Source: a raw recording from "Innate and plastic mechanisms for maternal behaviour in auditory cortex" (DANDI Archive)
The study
Mouse pups away from the nest emit ultrasonic distress calls, and virgin females can learn to retrieve them while co-housed with a mother and litter. The authors imaged calcium in excitatory or inhibitory neurons of female auditory cortex while playing pure tones, pup calls or tempo-morphed calls, to ask how much call sensitivity is innate and how experience and oxytocin shape it.

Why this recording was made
NV47 (C57BL/6), initially naive, was tested for retrieval every 12 h and imaged at several stages; this session is 24 h after her first retrieval. In vivo two-photon imaging of a calcium indicator (name not recorded) in inhibitory neurons; a cell brightens as calcium rises with firing. Prototypical calls (most common interval between syllables) and non-prototypical calls were played. The session label lists j8a (prototypical), j1a and j3a (non-prototypical); sound times are not stored, so no change can be tied to a particular call. One grey panel, 232 frames, about 0.26 s apart, 0-59.14 s, cut from raw frames 865-1098 of 1220. Running mean of 3 frames (0.8 s), slight smoothing, fixed contrast; no motion or bleaching correction. Scale not recorded; the picture may be rotated or mirrored.

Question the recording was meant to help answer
Do inhibitory neurons change brightness while calls are played, which ones, and how does their activity compare across call types and stages of co-housing?

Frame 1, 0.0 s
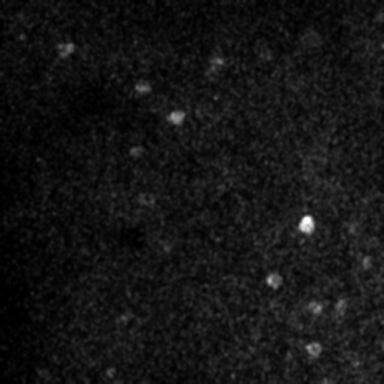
These are inhibitory neurons in the auditory cortex of a female mouse that began retrieving pups a day earlier. In mouse cortex such GABA-releasing cells are a minority, roughly one neuron in five or six, which fits the dozen or so scattered cell bodies here; the excitatory cells they control lie unlabelled in the dark tissue between them. When sound-driven input makes an interneuron fire, calcium enters through voltage-gated channels and binds the indicator, so its soma brightens quickly and then fades over about a second or more. By releasing GABA, these cells limit how strongly and when excitatory neurons respond, and so could help set which call tempos the cortex favours. The recording asks whether they respond to prototypical and tempo-altered calls as retrieval is learned.

At this moment one neuron far outshines the rest. It may be firing, or simply hold more indicator or resting calcium; one frame cannot separate these. Several neighbours are moderately bright, and at least one shows a dimmer centre, as expected when indicator stays in the cytoplasm and out of the nucleus. The others are barely above background, so they are probably quiet, weakly labelled or partly out of focus. Only changes over time will reveal activity.

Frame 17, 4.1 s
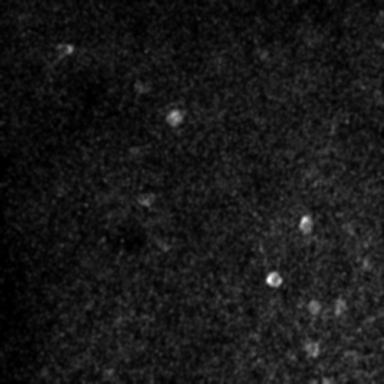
The two most active nearby interneurons trade places, but the leading one has company elsewhere in the field. The oval neuron that outshone the rest first brightens further, to a peak near 1.5 s that hides its dim nucleus, then loses more than half its signal by 3.3 s. That peak was therefore mostly raised calcium, not just heavy labelling, and the decline over about two seconds fits spiking that slowed or stopped while pumps and exchangers cleared calcium and the indicator released it. A cup-shaped distant interneuron does the same: it nearly doubles by 1.5 s and falls well below its starting level by 3.3 s. Its closest neighbour shows no such swing, so a change of focus is unlikely, and the two may share an input.

The round neighbour behaves differently. It gains a little by 1.8 s, then steps up near 3 s and is the brightest cell by 4.1 s, as a ring around a dim nucleus with a thin process, probably a dendrite. It may prefer other sounds, belong to another inhibitory subtype, or be released from the oval cell's inhibition; spontaneous firing is equally possible.

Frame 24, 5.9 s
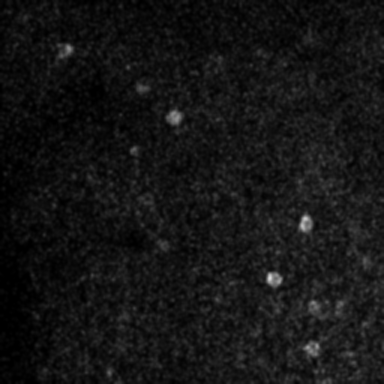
The round interneuron that led at 4.1 s holds its calcium for about a second and then starts to lose it, while no other cell takes over with a comparably sharp rise. Its soma stays near its peak until about 5.4 s and is roughly a fifth dimmer by 5.9 s, a shallower fall than the oval cell's loss of more than half in two seconds. Continued low-rate spiking probably kept refilling calcium as pumps and exchangers removed it, although slow unbinding from the indicator could also prolong the signal.

The oval neuron makes a small rise of its own, about a third, peaking near 5.1 s as its bright cap becomes a fuller ring around the nucleus. The cup-shaped distant cell brightens modestly at the same moment, as it did at 1.5 s. Two small coincident rises could reflect a weak shared input. However, the thin process near the round cell disappears and the whole field, including tissue between cells, is briefly brighter around 4-5 s, so a slight shift of the brain could contribute. The dim pair's modest fading is weak evidence for less firing.

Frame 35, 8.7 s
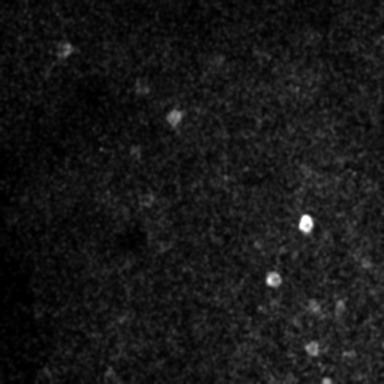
The oval interneuron enters a strong burst of activity while its round neighbour builds up more slowly. The oval soma first dims slightly, to a low around 7 s, then recovers by 8.2 s and surges by 8.7 s to become by far the brightest cell. The rise speeds up, which suggests that spikes arrived faster than pumps and exchangers could clear their calcium. The 0.8 s averaging blurs the onset, so the true start may be sharper. A small dim pit remains inside the bright soma, probably the nucleus, as expected if the calcium signal is mainly cytoplasmic.

The round neighbour falls to about 6.1 s and then climbs steadily, regaining nearly half its signal by 8.7 s. Both cells are therefore rising at the end, unlike the early trading of places, so they do not simply exclude each other. The dim pair shows no comparable surge and the cup-shaped distant cell only begins to brighten by 8.7 s, so a focus shift is unlikely to explain the oval burst. It could be a sound response, spontaneous firing, or release from inhibition by some other cell. A soma cut by the field's border also brightens around 8.4 s, which may be activity or slight drift.

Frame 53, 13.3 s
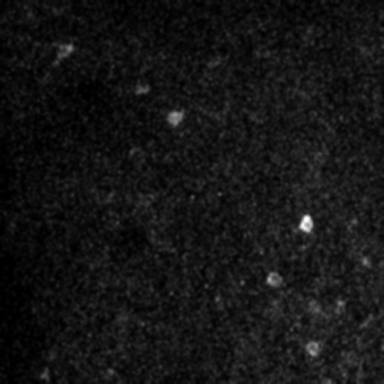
The oval interneuron's burst ends, and it then begins a second, smaller rise. Its soma stays near peak until about 9.5 s, then falls to a moderate level by 11.0 s as spiking slows and calcium is cleared over roughly 1.5 s. It remains well above most cells through 12.5 s, so some firing or residual calcium probably persists, before brightening again at 13.3 s. The cup-shaped distant cell and a smaller distant soma make brief, weaker rises that peak near 9.2-9.5 s and fade with it by 10.5 s, so the burst may have been driven by an input that reached several cells.

The round neighbour is only partly out of step. It dims with the oval cell between 9 and 10.2 s, then climbs alone to a high at 11.8 s and loses about half that signal by 13.3 s, leaving a faint ring around its nucleus. The whole field brightens slightly around 11.8-12.0 s, which may exaggerate that peak but not the later fall to a faint ring. Mutual inhibition would predict stricter alternation, so different inputs or independent firing fit at least as well. By 13.3 s the border soma has faded, perhaps through slight focal drift.

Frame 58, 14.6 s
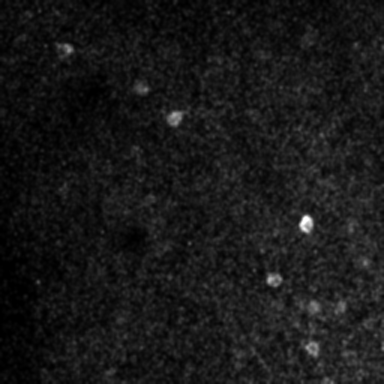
The oval interneuron sustains its second calcium rise instead of letting it decay. Its soma dips by about a tenth near 13.8 s, recovers, and is still climbing at 14.6 s, by far the brightest cell throughout. Continued spiking is probably replacing the calcium being cleared, because after its earlier burst the signal fell by almost half in a similar time. Its bright cap spreads into a fuller outline and the dim nuclear pit shrinks and changes shape, which could reflect either more cytoplasmic calcium or a slightly different slice through the cell.

The cup-shaped distant cell gains slowly alongside it, by more than a third between 13.8 and 14.6 s, continuing the tendency of these two to rise together. The inner member of the dim pair also becomes clearer and rounder. Shared input could raise calcium in all three, but fine processes change and the background brightens a little at the same time, so slight focal drift may add to these weak gains.

The round neighbour keeps a moderate signal, slightly stronger by 14.6 s, while the oval cell remains high. That weakens the case for strict alternation between them.

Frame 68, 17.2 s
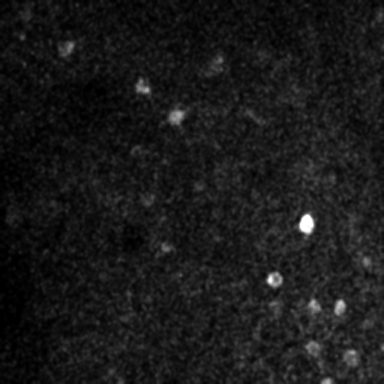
Several interneurons become active together as the oval cell pushes its calcium higher still. The oval soma brightens by about 15.4 s and is nearly filled by 17.2 s, so spikes are adding calcium faster than it is cleared. Its nuclear pit nearly disappears, but display clipping could hide it, so this does not show calcium entering the nucleus.

The cup-shaped distant cell almost doubles over the same 2.6 s, a smaller distant soma more than doubles, and the soma at the border also gains. The outer member of the dim pair rises twice, near 15.1 s and more strongly by 17.2 s, with a smaller gain in its partner. Beside the lowest ring-shaped cell, a previously faint soma emerges within about half a second from 16.4 s. The round neighbour brightens around 15.4 s and again by 17.2 s, so it is not simply inhibited by the oval cell.

Slight brain movement blurs the lowest ring and may sharpen some outlines. It is a poor explanation for the whole set, because cells lying between the risers change little. A shared input, whether sound, arousal or movement, is the likelier cause, though it does not reach every labelled cell.

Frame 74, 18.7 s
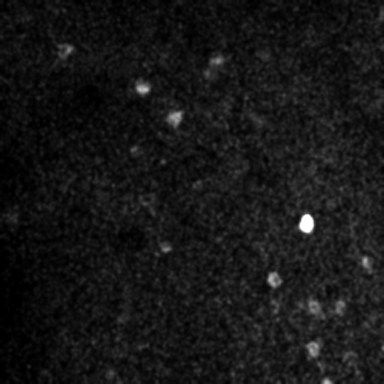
The shared episode reaches its height, then its members fall out at different times. The oval interneuron stays clipped from 17.2 to 18.7 s, so spikes are probably still replenishing its calcium, although changes at the top are hidden. The cup-shaped distant cell climbs to its peak at 18.4 s, about five times its quiet level near 4 s, and a second, fainter distant soma is still gaining at 18.7 s.

Other members are briefer. The outer pair cell peaks at 17.4 s and has lost more than half its signal by 18.7 s, and the soma beside the lowest ring-shaped cell fades over about the same time. The round neighbour dims over about a second from a bright ring to a moderate one. The soma near the field's edge starts later: it nearly doubles between 17.2 and 18.4 s, then begins to fall. These fast rises followed by decays of a second or so are what short groups of spikes would produce.

Some outlines still shift slightly, but drift would not brighten and dim separate cells in this staggered order. A common drive could evoke a brief burst in some interneurons and sustained firing in others.

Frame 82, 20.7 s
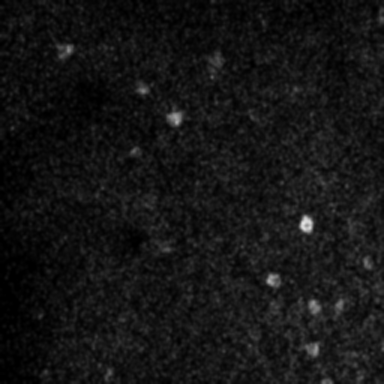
The oval interneuron and its distant partners come down together from the long shared episode. The oval soma starts to dim by about 19.5 s, shows its nuclear pit again by 20.2 s, and has lost over 40% of its clipped brightness by 20.7 s. The pit's return supports the earlier suspicion that clipping had hidden it. Spiking probably slowed and clearance overtook calcium entry. The cell remains the brightest, so some firing or residual calcium persists.

The cup-shaped distant cell loses more than half its signal over the same two seconds, while the cell closest to it holds steady, so its calcium is very probably falling too. The fainter distant soma, the soma near the field's edge and the one at the border also decline. Such a joint fall fits withdrawal of a common drive better than a focus shift, which should also have changed the steady cells.

The round neighbour keeps a moderate ring, with only a brief flicker near 20.2 s, while the oval cell falls. If the oval cell had been strongly suppressing it, some rebound might be expected; none is clear yet, which further weakens mutual inhibition.

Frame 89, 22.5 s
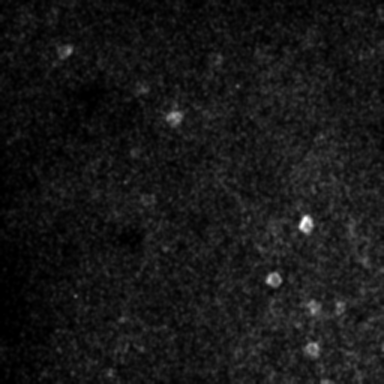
The oval interneuron keeps losing calcium until about 22.0 s, then brightens again by 22.5 s, mainly along one side and its tip. The decline fits clearance outpacing entry as its long episode winds down, and the upturn may be a fresh group of spikes, but its uneven pattern could also come from a different slice through the cell. The cup-shaped distant cell keeps fading until about 21.8 s and stays low, completing the joint decline that began before 20 s; it does not yet share the upturn.

A focal shift between about 21.5 and 22.3 s is the best explanation for the changes of outline. The round neighbour becomes a crisp ring around a dark nucleus, as expected if the plane now cuts nearer its middle, while the edge soma dims and the outline of the dim pair blurs. A thin curved process, probably a dendrite or axon, briefly appears between the pair, which does not show that they are connected. The round cell gains about a third as its ring sharpens, so this is weak evidence of rebound from inhibition.

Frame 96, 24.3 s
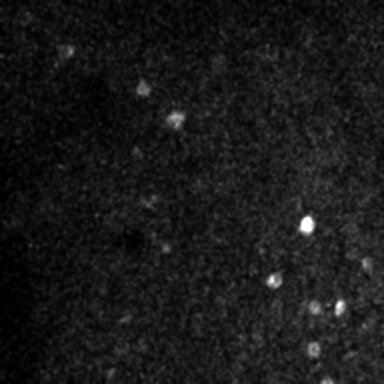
The oval interneuron enters a third episode of raised calcium, and other interneurons then join it almost in one step. The oval soma climbs by 23.0 s, pauses, then rises again to 24.3 s, filling in over its nuclear pit. The uneven upturn in the last note was therefore probably the start of renewed spiking rather than just a new slice through the cell.

At 24.1-24.3 s the outer member of the dim pair brightens abruptly. The cup-shaped distant cell, a smaller distant soma and the soma at the border gain within the same half second, while the lowest ring-shaped cell shows no comparable jump. The inner pair member gains a little. Near-simultaneous onsets in separated cells favour a shared input arriving about then, perhaps a sound or a change in arousal.

The oval cell leads by over a second, so it may respond to a weaker or different drive first. The round neighbour rises from about 23 s and is already starting to level off at 24.3 s. The background between cells brightens too, so movement or activity in fine processes may add to the weaker gains.

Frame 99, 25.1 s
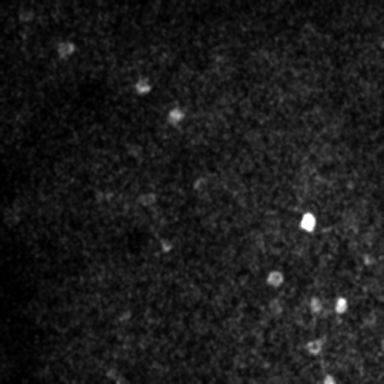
The step near 24.3 s grows into a clear joint activation of several interneurons, while the round neighbour drops out. The oval soma remains clipped, so continued spiking is probably maintaining its calcium, though changes at the top are hidden. The outer member of the dim pair fills in further and peaks around 24.8 s, then dims slightly by 25.1 s. Its inner partner stays much weaker, so this is its own calcium transient, probably from several spikes.

The response is not confined to this neighbourhood. The cup-shaped distant cell keeps climbing through 25.1 s, a smaller distant soma reaches its peak by about 24.6 s, and the soma at the border peaks near 24.8 s. A shared input that recruits part of the inhibitory population explains this better than separate chance events.

The round neighbour loses its bright side over about half a second and settles into a dimmer, even ring around its nucleus, so its brief rise ended while the others stayed high. Fine neurites appear around the oval cell as the background brightens and the tissue begins to move slightly sideways, so small changes in outline need not be activity.

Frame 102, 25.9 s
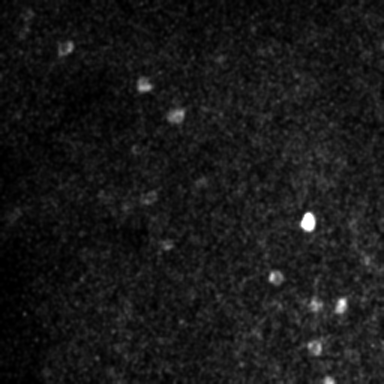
The jointly active interneurons begin to separate by how long they stay active. The outer member of the dim pair fades gradually from 25.1 s to a greyer, uneven outline by 25.9 s but remains brighter than its partner. An abrupt onset followed by a decline over more than a second is what a short spike burst and slower calcium clearance would produce. The soma at the border and a smaller distant soma weaken as well.

The oval soma and the cup-shaped distant cell do not. The oval cell remains clipped with no sign of decay, and the cup-shaped cell holds or slightly raises its signal, so both are probably still spiking. Cells with sustained and with brief responses therefore coexist under what may be one drive, perhaps because they differ in subtype or in the inputs they receive.

The round neighbour's ring turns brighter on one side around 25.3 s while its total signal drifts down, so I would read the lopsidedness mainly as the plane cutting the cell differently. The tissue moves a little sideways over this interval, which could alter outlines but is too small to account for the outer cell's steady fading.

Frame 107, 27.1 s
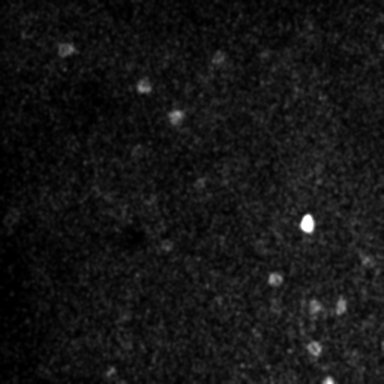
The outer member of the dim pair completes its calcium transient, and the sustained cells begin to follow it down. The outer cell dims in steps from 26.1 s, falling fastest after 26.4 s, and by 27.1 s is hardly brighter than its partner. The partner loses much less, so the fall is mostly real calcium clearance. From the abrupt onset near 24.1 s, the transient lasted about 3 s, with a decline of over two seconds, which fits a brief spike burst followed by slow removal and unbinding from the indicator.

The cup-shaped distant cell peaks at 26.4 s and then loses over a third of its signal by 27.1 s. The oval soma is still largely clipped, but it too peaks near 26.4 s and is slightly dimmer by the end, so its firing is probably slowing at about the same time. Matching turning points in two widely separated cells again point to a common influence.

Two cells run against this trend: the soma at the border brightens a second time by 27.1 s, and a fainter distant soma begins a slow rise. The shared influence therefore shapes the group loosely, not cell by cell.

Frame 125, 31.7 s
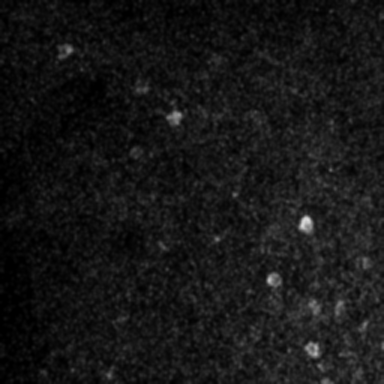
The oval interneuron ends its third clipped episode, but its calcium settles above that of its round neighbour. Its soma is still partly saturated at 27.9 s, then the saturated area shrinks, the nuclear pit shows by 29.4 s, and the cell reaches a low near 30.2 s at less than half its earlier brightness. Most of that fall comes between 28.2 and 30.2 s, which fits spiking that slows while pumps and exchangers clear calcium. Slight re-brightening by 31.7 s could mean sparse renewed firing.

The cup-shaped distant cell dims with it, dropping to its quiet level by about 30.0 s, and also regains a little afterwards. The soma cut by the field's border fades after 29.4 s as well, and a fainter distant soma, which had been rising, peaks near 29.2 s and declines. These cells lose signal within about a second of one another, so a shared loss of drive is more likely than drift.

The inner member of the dim pair brightens around 28.2-29.4 s, then fades, while its partner stays dim, probably a modest transient of its own. The round neighbour holds steady as the oval cell falls, again giving no sign of release from inhibition.

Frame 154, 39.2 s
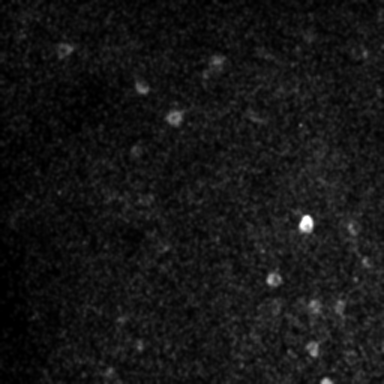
A group of interneurons becomes active together again, as around 24 s, which strengthens the case for a recurring shared input. The oval cell and the outer pair member are both dim at 33.0 s and bright by 34.3 s. The cup-shaped distant cell and a smaller distant soma begin rising in the same second, and the border soma and a fainter distant soma follow by about 35 s. The round neighbour and the inner pair member barely change, so a focus shift is unlikely to explain the jump.

The group then separates as before. The smaller distant soma peaks near 35 s, and the outer pair cell stays bright to 35.3 s and has faded by 36.6 s. The oval soma remains clipped to about then and shows its nuclear pit from 37.9 s. The cup-shaped cell peaks near 35.8 s and stays well above its quiet level, as do the border and fainter distant somata. A common drive could evoke a brief burst in some cells and sustained firing in others; a sound, arousal or movement could supply it.

The oval cell had fallen to about one and a half times the round neighbour's level by 33.0 s, so the raised level in the last note was only a pause in its decline.

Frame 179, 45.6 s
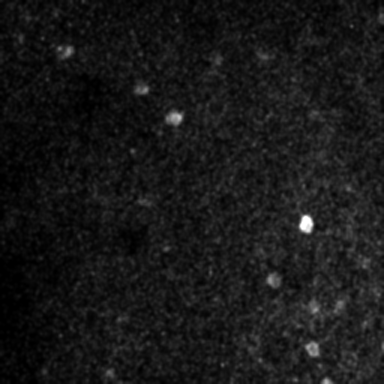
The oval interneuron keeps its calcium raised for the whole 6.4 s, rising and falling within that range. Its soma fills in over the nuclear pit by 40.2 s, shows the pit plainly again by 43.5 s, reaches a low near 44.8 s, and is brighter once more by 45.6 s. Fresh groups of spikes probably arrive before earlier calcium is cleared, although clipping hides the true size of the first peak.

The cup-shaped distant cell follows the same course: bright near 40 s, down to about a third of that by 43.3 s, and rising again from about 44.5 s. The two cells therefore still share part of their drive. The outer pair member shows no comparable surge during either upswing, so this drive can act without recruiting it.

The soma near the field's edge doubles by 40.2 s, holds to 41.2 s and falls back by 42 s, much as it did near 18 s. A faint cell beside it disappears as it appears, so some tissue movement is possible, but the return of the same transient alongside raised calcium in the oval cell makes firing more likely. The round neighbour loses its crisp ring and dims slightly.

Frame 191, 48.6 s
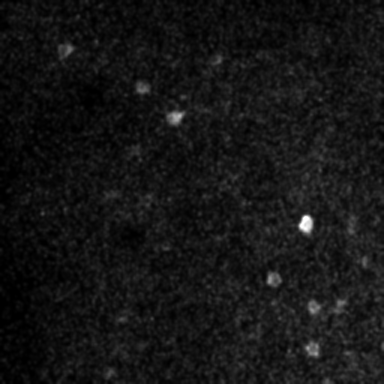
The oval interneuron still does not let its calcium fall to its neighbours' level, and it has now stayed raised for about 15 s since the jump near 34 s. Its soma is largely clipped at 46.1 s, dips with a faint nuclear pit around 46.6-47.1 s, fills in again by 47.9-48.1 s and dims once more by 48.6 s. Repeated groups of spikes probably top up its calcium. Slight movement is an unlikely cause, because the cup-shaped distant cell traces the same pattern: it halves between 45.9 and 46.6 s, doubles by 47.9 s, then begins to fall. Two distant cells matching each other within half a second suggests a common fluctuating input.

Because the oval cell dimmed so far at 33.0 s, heavy labelling or permanently high calcium cannot explain this. Ongoing firing, perhaps following the animal's internal state, is more likely than one sound response.

The outer pair member shows no matching transient and blurs around 47.6 s. Its inner partner gains somewhat near 47.9 s, the round neighbour stays low and the border soma continues to fade. The shared activity is now limited mainly to two cells.

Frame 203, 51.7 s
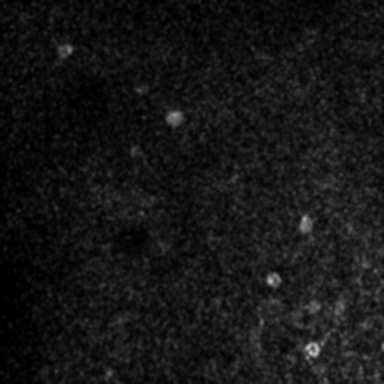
The oval interneuron and its cup-shaped distant partner end their long active episode together. The oval soma is clipped at 48.6 s, shows its nuclear pit by 49.7 s, then dims steadily until it is no brighter than the round neighbour at 51.7 s. The cup-shaped cell loses about two-thirds of its signal over the same three seconds, while the cell closest to it stays visible. The round cell does not fade either, so these are mostly real calcium clearance after spiking slowed or stopped in both. A smooth fall, without the earlier rebounds, suggests few new spikes. The round cell gains only some lopsided brightness, so release from inhibition still has little support.

The lowest interneuron changes late: between 51.2 and 51.7 s its ring brightens by more than half and a thin process, probably a dendrite, appears beside it. Calcium entering soma and dendrite together would look like this, but its nucleus also sharpens and other neurites emerge nearby, so a focal shift may explain much of it. That brief shift comes too late to account for the decline of the oval and cup-shaped cells.

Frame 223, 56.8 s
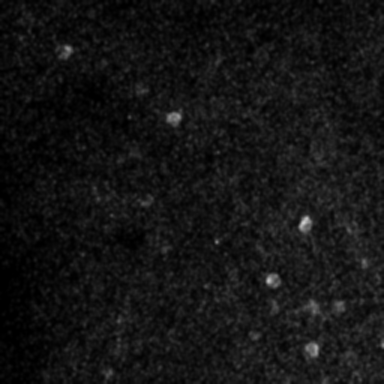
The oval interneuron's silence is brief: it starts a new, weaker calcium episode almost as soon as it reaches its low. Its soma is clearly brighter by 52.5 s and peaks near 53.0 s, dips by 53.8 s, then climbs to a higher peak around 54.8 s before showing its nuclear pit at 56.1 s and dimming further by 56.8 s. Two groups of spikes, each followed by clearance, would produce this double rise.

The cup-shaped distant cell rises with it, weakly, and both are down by 56.8 s. This time the round neighbour joins: it brightens by about half around 53 s, dips at 53.5-53.8 s, rises again by 54.3 s and fades by 56.1 s. Moving in step with the oval cell is the opposite of their early trading of places, and again argues against simple mutual inhibition. The cell nearest the cup-shaped one shows no such double rise, so focus alone is unlikely to explain it.

The outer pair member shows no matching rise, unlike around 17, 24 and 34 s. The lowest interneuron loses its crisp ring and process by about 52.7 s, faster than the calcium declines elsewhere, so its late change in the last note was probably mainly a focal shift.

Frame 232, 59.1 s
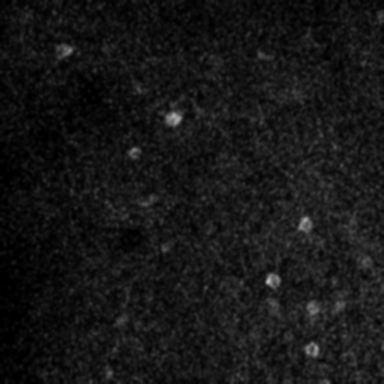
The oval interneuron finishes its last episode and ends near its neighbours' level, with no new surge. Its soma dims from 56.8 to about 57.5 s as clearance outpaces calcium entry, regains a little signal by 58.4 s, then settles into a moderate ring around its nucleus. A few spikes could explain that small rebound, but the plane is moving too: the round neighbour dims and recovers over the same period, briefly showing a short process at 57.9-58.4 s, and the lowest cell sharpens around a dark nucleus by 59.1 s. A small distant ring-shaped soma emerges by 58.9 s, through activity or the same movement. The cup-shaped distant cell stays at its quiet level and the dim pair stays weak, so the field ends with little shared activity.

Across this minute, the oval and cup-shaped cells went through repeated episodes of variable length together. Several other interneurons joined for parts of them, notably around 17, 24 and 34 s, while the round and lowest cells mostly did not. Without sound times, this shows partly coordinated activity among inhibitory cells, but not call preference or an effect of retrieval experience.

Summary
These auditory cortex interneurons release GABA, which limits when and how strongly excitatory neurons fire. Spikes admit calcium that brightens the soma, and clearance then dims it over seconds. The strongest activity came from one oval interneuron. It peaked at 1.5 s and 9 s, stayed raised from 13.3 to 20 s, was high again from about 23 to 28 s, and stayed active with partial dips from 34 to 48.6 s. It fell to the round neighbour's level by 51.7 s, made a weaker double rise to 54.8 s, and ended low.

It was not alone. A cup-shaped distant cell rose and fell with it for the whole minute (correlation 0.82). A smaller and a fainter distant soma, the border soma, the edge soma and the outer member of the dim pair followed more loosely (0.5-0.65). The joint episodes near 17, 24 and 34 s were clearest. The round and lowest cells showed no consistent relation. Labelled tissue elsewhere looked the same when the oval cell was bright or dim, so focus is unlikely to explain this. Small drift and brief field-wide brightening still colour the weakest changes.

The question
Partly. Some inhibitory neurons clearly change brightness: the oval and cup-shaped cells repeatedly, the outer pair member at least three times (peaks near 17.4, 24.8 and 34.8 s), and the edge soma twice (18.4 and 41 s). Others changed little or on their own schedule, so the population responds in part, not as a whole.

Whether calls caused any of this is unanswered because sound times are missing, so call types cannot be compared. Two other recordings of the same field, one from this stage and one from 24 h before first retrieval, show the oval and cup-shaped cells active together (0.85 and 0.67). The coupling therefore was not unique to this recording or to this call set. Single recordings still cannot show an effect of co-housing or retrieval.

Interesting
1. A subset of interneurons shares slow episodes lasting about a second to 15 s. I am confident of the shared activity but not its cause. In mouse visual cortex, spontaneous correlations are stronger within an inhibitory subclass, and brain state modulates subtypes differently (PMC9279161), so these cells may be one subtype following arousal or movement. Imaging in silence with pupil and movement tracking, then identifying PV, SOM or VIP cells, would test this.

2. Within a shared episode, the outer pair member and smaller distant soma stop early, while the oval and cup-shaped cells persist. One input could evoke brief bursts in some cells and sustained firing in others. Confidence is moderate, from three episodes. Aligning many episodes to sound times, with shuffled controls, would test it.

3. The round neighbour showed no clear rebound when the oval cell fell silent, at 20-22 and 48.6-51.7 s, and rose with it at 53-55 s. The oval cell may inhibit it weakly or not at all. Confidence is low to moderate, because calcium can miss subthreshold inhibition. Stimulating the oval cell optically while recording from its neighbour would test this.

